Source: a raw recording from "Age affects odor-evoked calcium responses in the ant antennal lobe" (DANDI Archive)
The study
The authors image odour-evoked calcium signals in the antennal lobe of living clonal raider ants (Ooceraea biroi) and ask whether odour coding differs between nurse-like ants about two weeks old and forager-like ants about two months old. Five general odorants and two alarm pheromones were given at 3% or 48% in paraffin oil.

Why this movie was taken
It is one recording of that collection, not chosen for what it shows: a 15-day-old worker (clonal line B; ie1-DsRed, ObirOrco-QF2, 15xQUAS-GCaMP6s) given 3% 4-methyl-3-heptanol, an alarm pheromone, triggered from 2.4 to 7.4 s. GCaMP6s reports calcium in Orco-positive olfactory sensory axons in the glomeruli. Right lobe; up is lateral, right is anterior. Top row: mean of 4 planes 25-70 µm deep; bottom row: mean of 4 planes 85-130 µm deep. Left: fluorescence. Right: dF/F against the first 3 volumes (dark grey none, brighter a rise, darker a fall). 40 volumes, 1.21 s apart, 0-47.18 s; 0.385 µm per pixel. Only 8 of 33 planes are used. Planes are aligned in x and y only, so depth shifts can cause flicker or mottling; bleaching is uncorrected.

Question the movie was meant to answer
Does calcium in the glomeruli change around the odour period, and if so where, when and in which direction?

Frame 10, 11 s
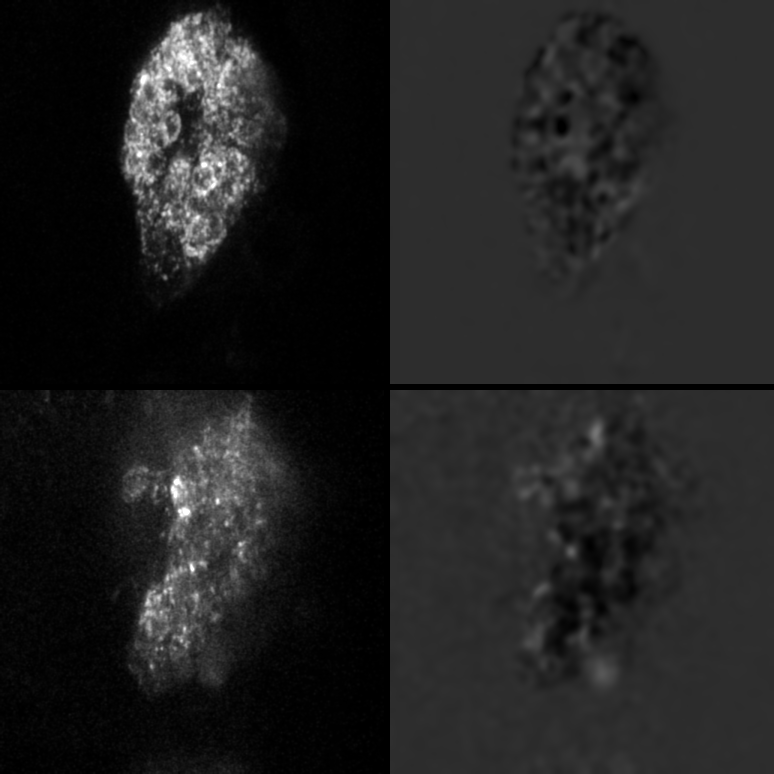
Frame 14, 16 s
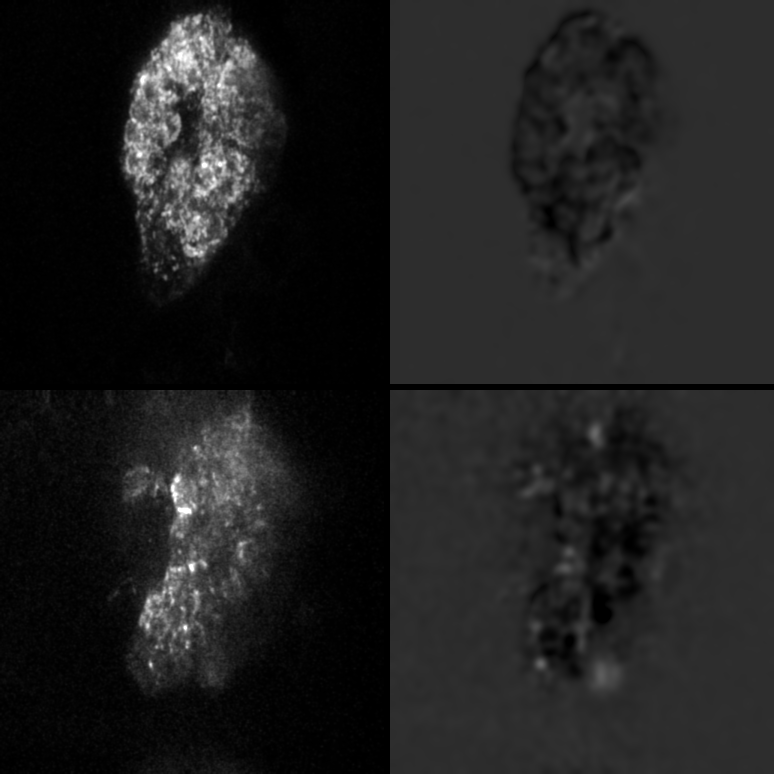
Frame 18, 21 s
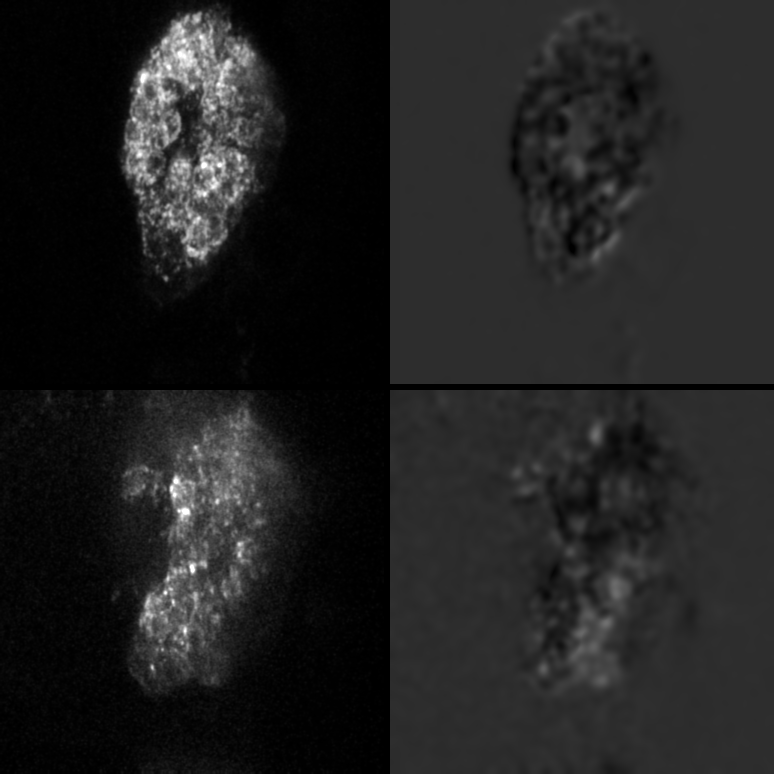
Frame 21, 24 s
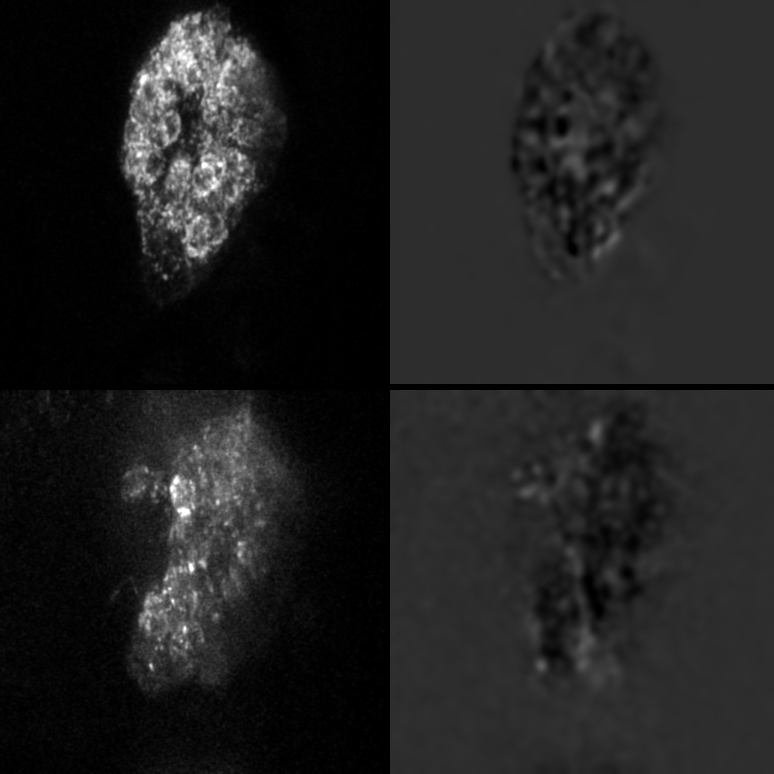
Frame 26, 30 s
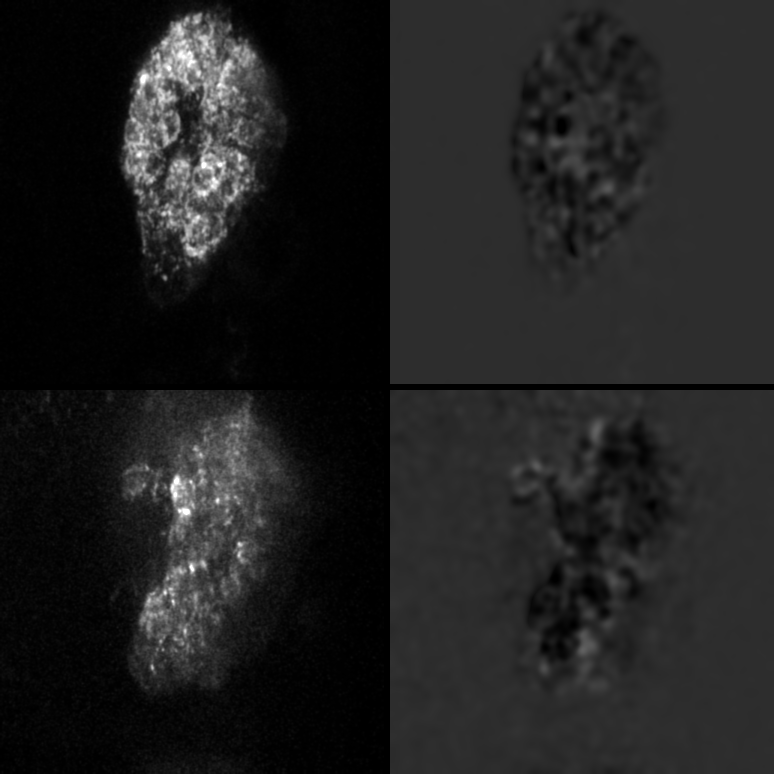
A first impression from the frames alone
One glomerulus-sized patch rises about when the alarm-odour trigger ends and stays up for some 20 s. Seen: the patch is barely visible at about 8 s, clear at 10-11 s, near 20% at 12-21 s, about 10% at 22-28 s and near baseline by 31 s. It stays bright through the 16 s depth jump, and is near zero when the shallow lobe regains that depth at 33-35 s. My notes record the same place rising in a second recording of this ant. Known: GCaMP6s usually clears within seconds after firing stops. Inference: the receptor axons probably keep firing for 10-20 s after the trigger, through lingering odour, slow receptor inactivation or a slow second messenger at the terminal. The rest of the visible lobe gives no equally convincing response, so 3% pheromone may reach the brain through very few channels. Movement shifts the patch by up to about 10%, and both decay steps coincide with movement, so size and decay are approximate.

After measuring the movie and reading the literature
One smell centre responds slowly to alarm odour
In one young ant's brain, a small odour-processing unit brightens a few seconds after a puff of alarm odour and takes about 20 seconds to fade, and in the same ant it also brightens and fades slowly with an ordinary odour, so neither the timing nor the long tail is special to alarm.

Receptor axons carry odour signals into glomeruli of the ant brain. Does one deep medial glomerulus respond late and long to 3% 4-methyl-3-heptanol?

Three tests could not be run: odour measured at the antenna, a solvent blank in this ant, and registration of all 33 planes. The cause of the slow tail therefore stays untested.

What is seen is solid for one ant. A patch 9-10 µm wide crosses half-maximum at 9.7 s, peaks near +50% at 13-15 s, crosses half again at about 23 s and is gone by 30 s. None of 606 small or 176 larger boxes elsewhere equals it, although the patch was picked by eye and two small spots exceed it briefly at other times. The same depth excursion finds it bright at 17-19 s and dim at 33-35 s, and depth matching preserves the rise.

It recurs in 2 of 2 other recordings of this ant, one with the same pheromone and one with 3-hexanone. Evidence from other ants is weaker. Both pheromone recordings rise at the matched place, but one follows a depth component (r=0.66) and the other rises lobe-wide; the one ethanol recording shows nothing clear. In the pheromone repeat the patch also correlates with depth (0.48), but it stays bright after depth returns.

3-hexanone gives half-rise at 7.3 s and 12-17 s above half-peak in the same patch, and 9.7-29 s at four other sites. So the tail is not special to pheromone or glomerulus. The late start is not an OFF response: the authors describe a 3 s valve delay and expect peaks in frames 9-14.

Could processing have made it? Each panel averages four planes 15 µm apart, aligned only in x and y, so averaging dilutes amplitude and lets depth shifts alter it; size and the later decay step are approximate. Smoothing broadens the display patch, and dim-pixel damping halves its amplitude. None of these explains a rise present in fluorescence at matched depth. Only 8 of 33 planes were seen, so counts of responding glomeruli are not possible.

The nearest paper opened is the source itself, PMC11265976: sparse alarm responses, six focal glomeruli, all excited by 3-hexanone in young ants. Slow return is described in Camponotus and prolonged receptor-axon calcium in flies. What is left is a duration at 3% in one ant.

Verdict: observation confirmed. Lingering odour with ordinary slow kinetics is likeliest but inferred; pheromone-specific persistence and "few channels" are not supported.

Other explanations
1. Depth shift (about 4%). For: the lobe moves; in rec_16038652 a depth shift spans frames 5-16 and the patch correlates 0.48 with it. Against: 0.01 in the main movie; in rec_16038652 the patch is still about +45 to +60% at frames 20-24 after depth returns; depth matching keeps the rise in 3 of 3.
2. OFF or rebound response (about 4%). For: coincides with trigger end. Against: valve delay, and 3-hexanone half-rise at 7.3 s in the same patch.
3. Pheromone- or glomerulus-specific sustained firing or slow second messenger (about 10%). For: outlasts 5 s; slower rise for 4-methyl-3-heptanol. Against: similar tail with 3-hexanone and at other sites; a less volatile odorant gives the same slowness. Untested.
4. Air-flow or mechanical response (about 5%). For: it answers both odours tried in this ant, and I have no blank. Against: 0 of 1 clear with ethanol, but in another ant; authors report constant baseline to paraffin oil.
5. Indicator decay alone (under 5%): established GCaMP6s decay is of order seconds, shorter than 12-19 s above half.

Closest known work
Nearest: PMC11265976 (opened), same dataset; sparse glomerular alarm responses, same glomeruli excited by 3-hexanone. Left as new: only a measured duration at 3% in one young ant.
PMC2841603 (opened, passages): Camponotus fellah projection neurons, 1 s odour, slow return over several seconds, some prolonged or peaking after the stimulus. Differs: output neurons, shorter stimulus and tail.
PMC5960692 (opened, passages): Drosophila, prolonged post-stimulus calcium in receptor axons and later stages, odour pulses verified by photoionisation detector. Differs: tails of seconds, general odours.
PMC4994068 (opened, passages): Drosophila receptor neurons fire longer at high dose, presynaptic calcium substantially prolonged. Differs: high dose, fly.
PMC4177743 and PMC6581506 (search abstracts only): SNMP1 and rapid termination of pheromone activity; sustained receptor-axon calcium. Leads, not tests.
The 2023 90-day-old ant study (reference 18) was not found in the accessible set.

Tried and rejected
- OFF response and motion artefact: rejected as above.
- My earlier claims corrected after a check: "no other place rose as much" holds for the main movie's 9-19 frame boxes only; in the repeat 2 of 535 small boxes, and with 3-hexanone 6 of 504, match or exceed the patch. "Two glomeruli limit the delivery tail to 9.7 s" dropped: the value depends on disc size and measure.
- "Rest of lobe silent": a lateral deep spot (x=205, y=42) rises to about +40% at 6 s and fades over 30 s. It sits among bright textured tissue, does not rise at the matched place in the pheromone repeat (-12 to -25%, then near 0) and reaches only about +10-20% with 3-hexanone. Probably motion, not excluded as a response.
- "Very few channels" at 3%: not general; 1 of 4 recordings with this odour and dose (rec_16041556) shows a lobe-wide deep rise, not checked for depth in 3D.
- Unshifted search windows hit their edges in 3 of 3 other ants; replaced by shift-matched positions.

